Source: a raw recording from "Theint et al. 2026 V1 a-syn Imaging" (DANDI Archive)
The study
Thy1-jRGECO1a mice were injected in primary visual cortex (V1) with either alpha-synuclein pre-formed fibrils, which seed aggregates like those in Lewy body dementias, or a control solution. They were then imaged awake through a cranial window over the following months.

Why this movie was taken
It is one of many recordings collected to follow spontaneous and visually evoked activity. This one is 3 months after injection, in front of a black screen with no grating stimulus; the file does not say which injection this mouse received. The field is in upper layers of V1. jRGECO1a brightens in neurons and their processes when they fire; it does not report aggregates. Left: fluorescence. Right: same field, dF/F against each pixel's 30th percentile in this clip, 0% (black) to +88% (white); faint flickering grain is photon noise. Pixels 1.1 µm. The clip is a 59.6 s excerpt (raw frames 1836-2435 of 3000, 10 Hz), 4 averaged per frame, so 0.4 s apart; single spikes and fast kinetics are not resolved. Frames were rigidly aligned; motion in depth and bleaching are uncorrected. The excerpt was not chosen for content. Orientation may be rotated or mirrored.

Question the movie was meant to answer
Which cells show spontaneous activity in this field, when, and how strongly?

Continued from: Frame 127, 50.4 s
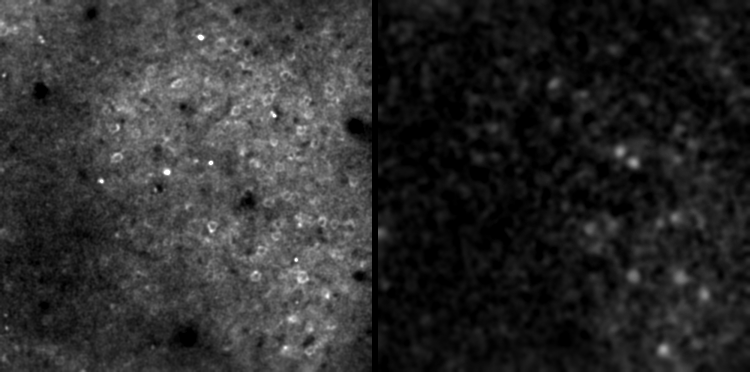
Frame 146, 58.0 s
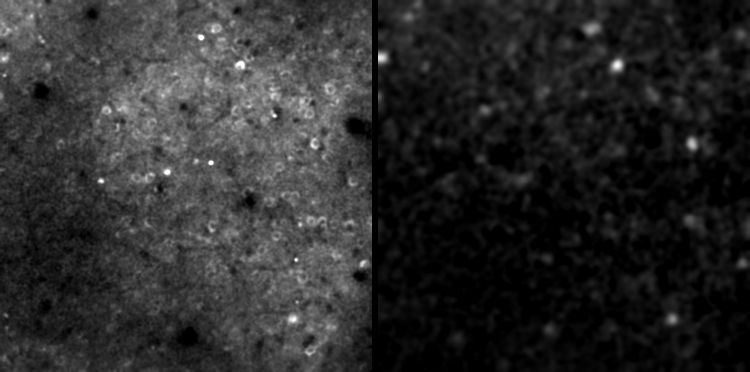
Single pyramidal neurons fire against an otherwise quiet network, and several then burst together. The modest responses of 50.4 to 51.2 s fade by 51.6 s and dF/F is almost absent by 52.8 s. One soma rises over 53.2 to 53.6 s and another bursts at 54.4 s. At 55.6 s one soma beside a steady bright body stands alone at about two-thirds of the dF/F scale over a baseline field, and is at about a third in the same place at 56.0 s. Field-wide brightening cannot produce that, so it very probably fired.

Two close neighbours, about one cell body apart, are bright at 54.4 and 56.8 s respectively. They are different cells, so this is not one neuron refiring.

At 57.6 s at least three somata inside the field, and one at its edge, go to the top of the scale in the same frame. The outlines of the three were visible at 57.2 s with little or no dF/F, so although the plane shifts, this is the best case here for neurons firing together, perhaps on shared recurrent or arousal-related input; diffuse signal jumps too. By 58.0 s the burst is already passing: one cell is still high, the others are falling. An upper soma from 56.8 s stays modestly raised, probably with continued spiking.

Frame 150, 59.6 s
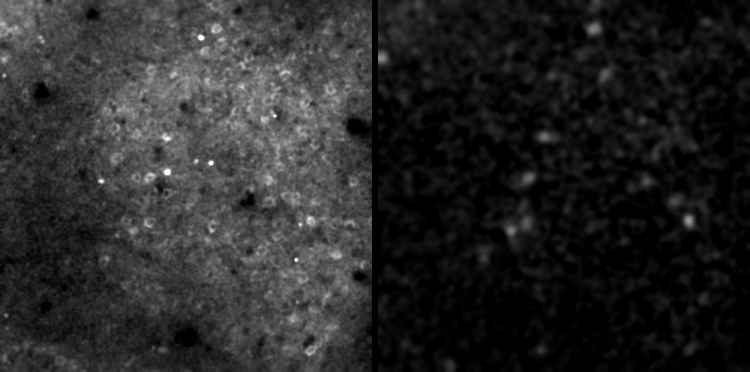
The clip ends with the shared burst clearing, then sparse, modest calcium signals in pyramidal neurons. The three strongest somata of 58.0 s fall further by 58.4 s, two of them to weak signals, while diffuse signal stays about level. The plane changes no more than usual, and the outline of the brightest remains visible, so calcium clearance is the simplest explanation. By 58.8 s dF/F is almost absent even on the poorly labelled side, and it stays low at 59.2 s, so the network is probably quiet for about half a second.

At 59.6 s diffuse signal returns with several somata. One in a row of rings, low at 58.0 s, is now the brightest, and an upper soma also reappears; renewed firing is likely, though their onsets fall within a single frame. A compact bright body and a cluster beside and below a steady bright body are newly raised; their onsets are uncertain.

Overall, the movie supports brief, scattered firing with a few moments when several neurons rise together; depth motion makes exact counts of those moments unreliable.

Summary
Pyramidal neurons in upper-layer V1 admit calcium through voltage-gated channels when they spike. jRGECO1a brightens with that calcium and dims within a few tenths of a second as it is cleared (half-decay 0.11-0.18 s in anaesthetised Thy1-jRGECO1a V1, PMC6181368), so signals lasting a second or more imply continued spiking. With no grating shown, the drive is probably recurrent input and behavioural state.

Activity was sparse: typically about three somata stood clearly above their surroundings, while most rings stayed near baseline. The opening leader was the most active cell, strongly raised at 0.0 to 0.8, 3.2 to 4.0, 16.4 to 18.8, 27.2 to 28.4 and 42.0 to 43.2 s, and more modestly in between. Single bursts came from other cells, for example at 11.6, 20.0, 31.6, 33.6, 47.6 and 55.6 s. Around ten cells were up together near 3.6 to 4.0, 16.8, 32.8 to 33.6 and 41.2 to 42.4 s, and at least four at 57.6 s. Quiet spells fell near 14.0 to 14.8, 22.0, 45.6 to 47.2, 51.6 to 52.8 and 58.8 to 59.2 s. Beaded, dendrite-like processes brightened at 27.6 and 33.6 s.

The tissue also moved in depth, with abrupt changes of plane near 10.0, 15.2 to 15.6, 29.6, 41.2 and 48.4 s. Diffuse signal swung with little relation to these, and tended to be high when more somata were active, so part of it is probably neuropil activity.

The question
The movie answers partly. It identifies a minority of somata that fired spontaneously, mostly in brief bursts. The best evidence is dF/F changing while the ring stays visible: one cell at 20.0, 37.2 and 48.4 s, another at 37.6 and 40.4 s, the opening leader at 27.2 to 28.8 s, and the handover at 41.2 to 42.8 s, when the plane was steady. The strongest exceeded the +88% display limit, so their peaks are unknown, and dF/F does not give spike counts.

Onsets are known only to about 0.4 s, and a complete list of active cells is not possible because the plane moves. Shared firing is likely at 57.6 s, when several cells already in view rose in one frame, but its extent is not established. One clip cannot show whether fibrils altered activity.

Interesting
1. A few neurons fire again and again. Besides the opening leader, a cell beside a steady bright body and one between them rose with the leader at 3.6, 16.4 and 42.4 s. They may be a recurring assembly or a small, more excitable subset. Confidence that the leader recurs is high; for the trio as an assembly it is low to moderate, because the field also looks alike at those times and a returning plane could reveal them together. Volumetric imaging with a calcium-independent marker would test it.

2. Several compact, very bright bodies persist while nearby rings vanish. jRGECO1a is known to accumulate in lysosomes as bright spots with a weaker response (PMC4846379), a plausible source; autofluorescent deposits, highly expressing cells or processes running through depth are others. Their persistence is clear; their identity is unknown. Depth stacks, emission spectra and matched histology, including lysosomal and alpha-synuclein staining, would separate these options.

3. Some shifts of the plane coincide with apparent population activity, as at 41.2 and 57.6 s. Locomotion, breathing or arousal could move the brain, and arousal could also change firing. Motion is clear, but its link to firing is a guess. Full-rate 10 Hz frames, pupil, running and breathing records, and a static reference fluorophore would help separate them.

